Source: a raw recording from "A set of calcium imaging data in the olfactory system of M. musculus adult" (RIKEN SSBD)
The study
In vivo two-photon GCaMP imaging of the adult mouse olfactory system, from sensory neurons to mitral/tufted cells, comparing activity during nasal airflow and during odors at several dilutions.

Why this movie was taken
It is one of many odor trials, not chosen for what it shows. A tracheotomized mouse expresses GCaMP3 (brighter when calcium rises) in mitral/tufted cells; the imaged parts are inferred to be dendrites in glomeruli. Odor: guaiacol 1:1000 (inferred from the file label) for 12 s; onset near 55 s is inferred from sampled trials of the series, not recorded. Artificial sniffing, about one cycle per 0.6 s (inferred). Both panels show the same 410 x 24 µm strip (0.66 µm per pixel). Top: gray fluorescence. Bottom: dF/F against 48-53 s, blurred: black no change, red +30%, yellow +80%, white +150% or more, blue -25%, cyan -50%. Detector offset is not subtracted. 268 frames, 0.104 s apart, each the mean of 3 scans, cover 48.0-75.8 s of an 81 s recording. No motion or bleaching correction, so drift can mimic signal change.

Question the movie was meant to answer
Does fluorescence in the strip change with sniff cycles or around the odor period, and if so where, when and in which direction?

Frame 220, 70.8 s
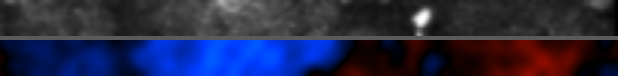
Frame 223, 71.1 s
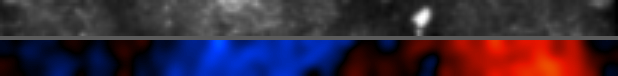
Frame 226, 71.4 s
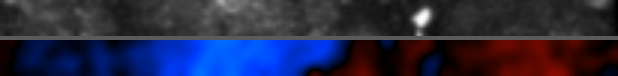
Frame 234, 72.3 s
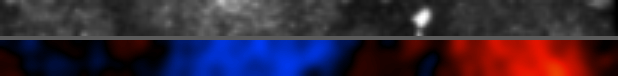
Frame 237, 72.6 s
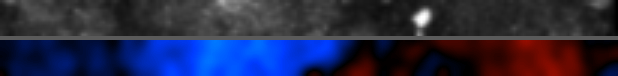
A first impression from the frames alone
A glomerulus almost blind to clean-air sniffs follows every sniff after strong guaiacol excitation. Before the odor these tufts moved by under 2% per sniff. From 68.6 s they show a pulse on each sniff, peaking about 16-26% above baseline and falling to about 5-11% between, with no fading by 75 s. Fading would be expected if odor were simply washing out, although mucus-bound or tubing-bound guaiacol could last longer, especially since this glomerulus is very sensitive to it. Inference: the odor may have raised the gain of airflow responses, through a receptor or cAMP-dependent increase in mechanosensitivity, raised terminal calcium, or more excitable tufts. This gain occurs while the airflow-driven core loses its pulses, so the pattern of airflow-driven glomeruli has changed after one odor.

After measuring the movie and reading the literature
Sniff-by-sniff pulses return after guaiacol ends
In four of four trials in one mouse, a strongly odor-driven glomerulus lost its sniff pulses for about a second after the smell ended and then brightened with each sniff to the end of the clip, perhaps because traces of the smell were still being inhaled, which was not measured.

The cause of this effect is untested. No odor measurement, blank, dilution or flow change comes with these movies, and everything rests on one glomerulus in one mouse, in four trials.

What is seen is clear. The central glomerulus of the strip pulses with every artificial sniff in clean air, the left one weakly, and the right one is dim and almost still. Guaiacol drives the right one hardest at onset. After odor, in 4 of 4 trials, its sniff pulses are 33-40% of gray baseline against 7-9% before, and 4-5 times larger in absolute units too. On the dF/F panel the figures are about 13-16% against 3-4%. Averaging three scans leaves nearly six samples per sniff; the gap and soma barely follow; drift is slow. Processing or motion is therefore an unlikely cause.

Two details change the first reader's picture. A small but significant pulse is already there before odor in every trial. And in 4 of 4 trials the pulses nearly vanish for two cycles after offset, then return and grow; pulses added to the same decay were recovered, so the silence is real.

The reader inferred raised airflow gain. I do not find it supported, though it is not excluded. The left glomerulus, with odor pulses of equal absolute size, shows a slightly smaller clean-air pulse afterwards in 4 of 4 trials. Its early peak was only half as large, so this counts only against a general rule. Gain would also have to appear after a delay.

I favour trace guaiacol still being inhaled and read by the strip's most strongly driven glomerulus as it recovers from adaptation or after-depression. The mean level stays raised, and pulses come 57-77 ms later than during odor. The nearest paper I opened, PMC6597857, sees small transients just after odor under artificial inhalation and ascribes them to incomplete clearance.

Several measurements go against this. Simple washout should be strongest first, and it is not. Amplitude does not fall significantly (p = 0.18); the mean level does, only just (p = 0.04). The phase also matches the pre-odor pulse, as gain would predict. The map resembles the odor map, but so does the pre-odor map. Residual odor alone does not explain the depressed core, which leaves room for disinhibition.

I put residual odor at 65%, airflow gain 18%, disinhibition 13%. What may be new is the silence and regrowth in one of two odor-driven glomeruli. The probable source, Iwata et al. 2017, was not opened and may already plot it.

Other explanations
1. Raised gain of airflow responses (reader's inference), about 18%.
For: phase close to the pre-odor pulse in 4/4 (within 31 ms); no significant amplitude decay.
Against: near silence for two cycles after offset in 4/4, so the gain would have to be delayed. The left glomerulus, with equal absolute odor pulses (20.5 vs 20.2 units) and late rise 22-26 vs 31-36 units, gains nothing: 6.6->6.2, 5.6->5.1, 5.6->4.0, 7.4->4.7%, lower in 4/4. Its early peak was half as large, so this opposes only a general excitation rule.

2. Disinhibition or rebound while the neighbouring core is suppressed, about 13%.
For: the core falls about 20 units as the right pulses build.
Against: the left glomerulus is not released. Untested: four trials are too few for covariance.

3. Motion, focus drift, scatter or processing, under 4%.
Against: absolute units agree, gap and soma barely pulse, drift is slow and under 1.3 px.

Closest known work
Nearest opened: PMC6597857 (passages opened). Same: two-photon GCaMP imaging of bulb neurons in anesthetized mice with artificial inhalation; small transients immediately after odor, attributed to incomplete clearance from in front of or inside the nasal cavity. Differs: 0.25 Hz inhalation. Left as new here: the two-cycle silence and regrowth, and its presence in one of two odor-driven glomeruli, in one animal; not seen described in the passages I read.

PMC3761593, Patterson, Lagier and Carleton 2013, 'odor afterimage': not in the open collection, title only. It may report post-odor bulb activity; untested.

PMC5960692 (passages opened): Drosophila post-odor responses, whose pattern does not correlate with the odor pattern.

PMC4585128 (passages opened): mouse glomerular habituation after 30 s odor, attributed to peripheral adaptation with recovery over minutes, much slower than the 1-3 s recovery needed here.

PMC7378796 (passages opened): sniff-locking of sensory and output neurons; no post-odor gain change in the passages read.

PMC6397952 (passages opened): mitral/tufted responses to concentration change; adaptation proposed as memory.

PMC13684750 (preprint, passages opened): metabolite-driven inputs delayed within the sniff; guaiacol not found in the text searched.

PMC4299258 (mechanosensitivity of odorant receptors): could not be opened.

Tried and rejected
- Noise: 86-87% of power at the sniff frequency against a permuted maximum of 24-30%.
- Motion, focus: slow drift under 1.3 px.
- Scatter from core: gap pulses only 1.7-2.9% after odor.
- Low-F0 scaling: rise also present in absolute units, 4/4.
- Silent gap as a fitting failure: injected pulses recovered, 4/4.
- Spatial map as a test of mechanism: dropped, since the pre-odor map also resembles the odor map.
- Phase as a test of mechanism: dropped, it fits both readings.
- Simple monotonic washout: rejected as a full account.
- Not possible: blank, dilution, flow change, odor measurement.

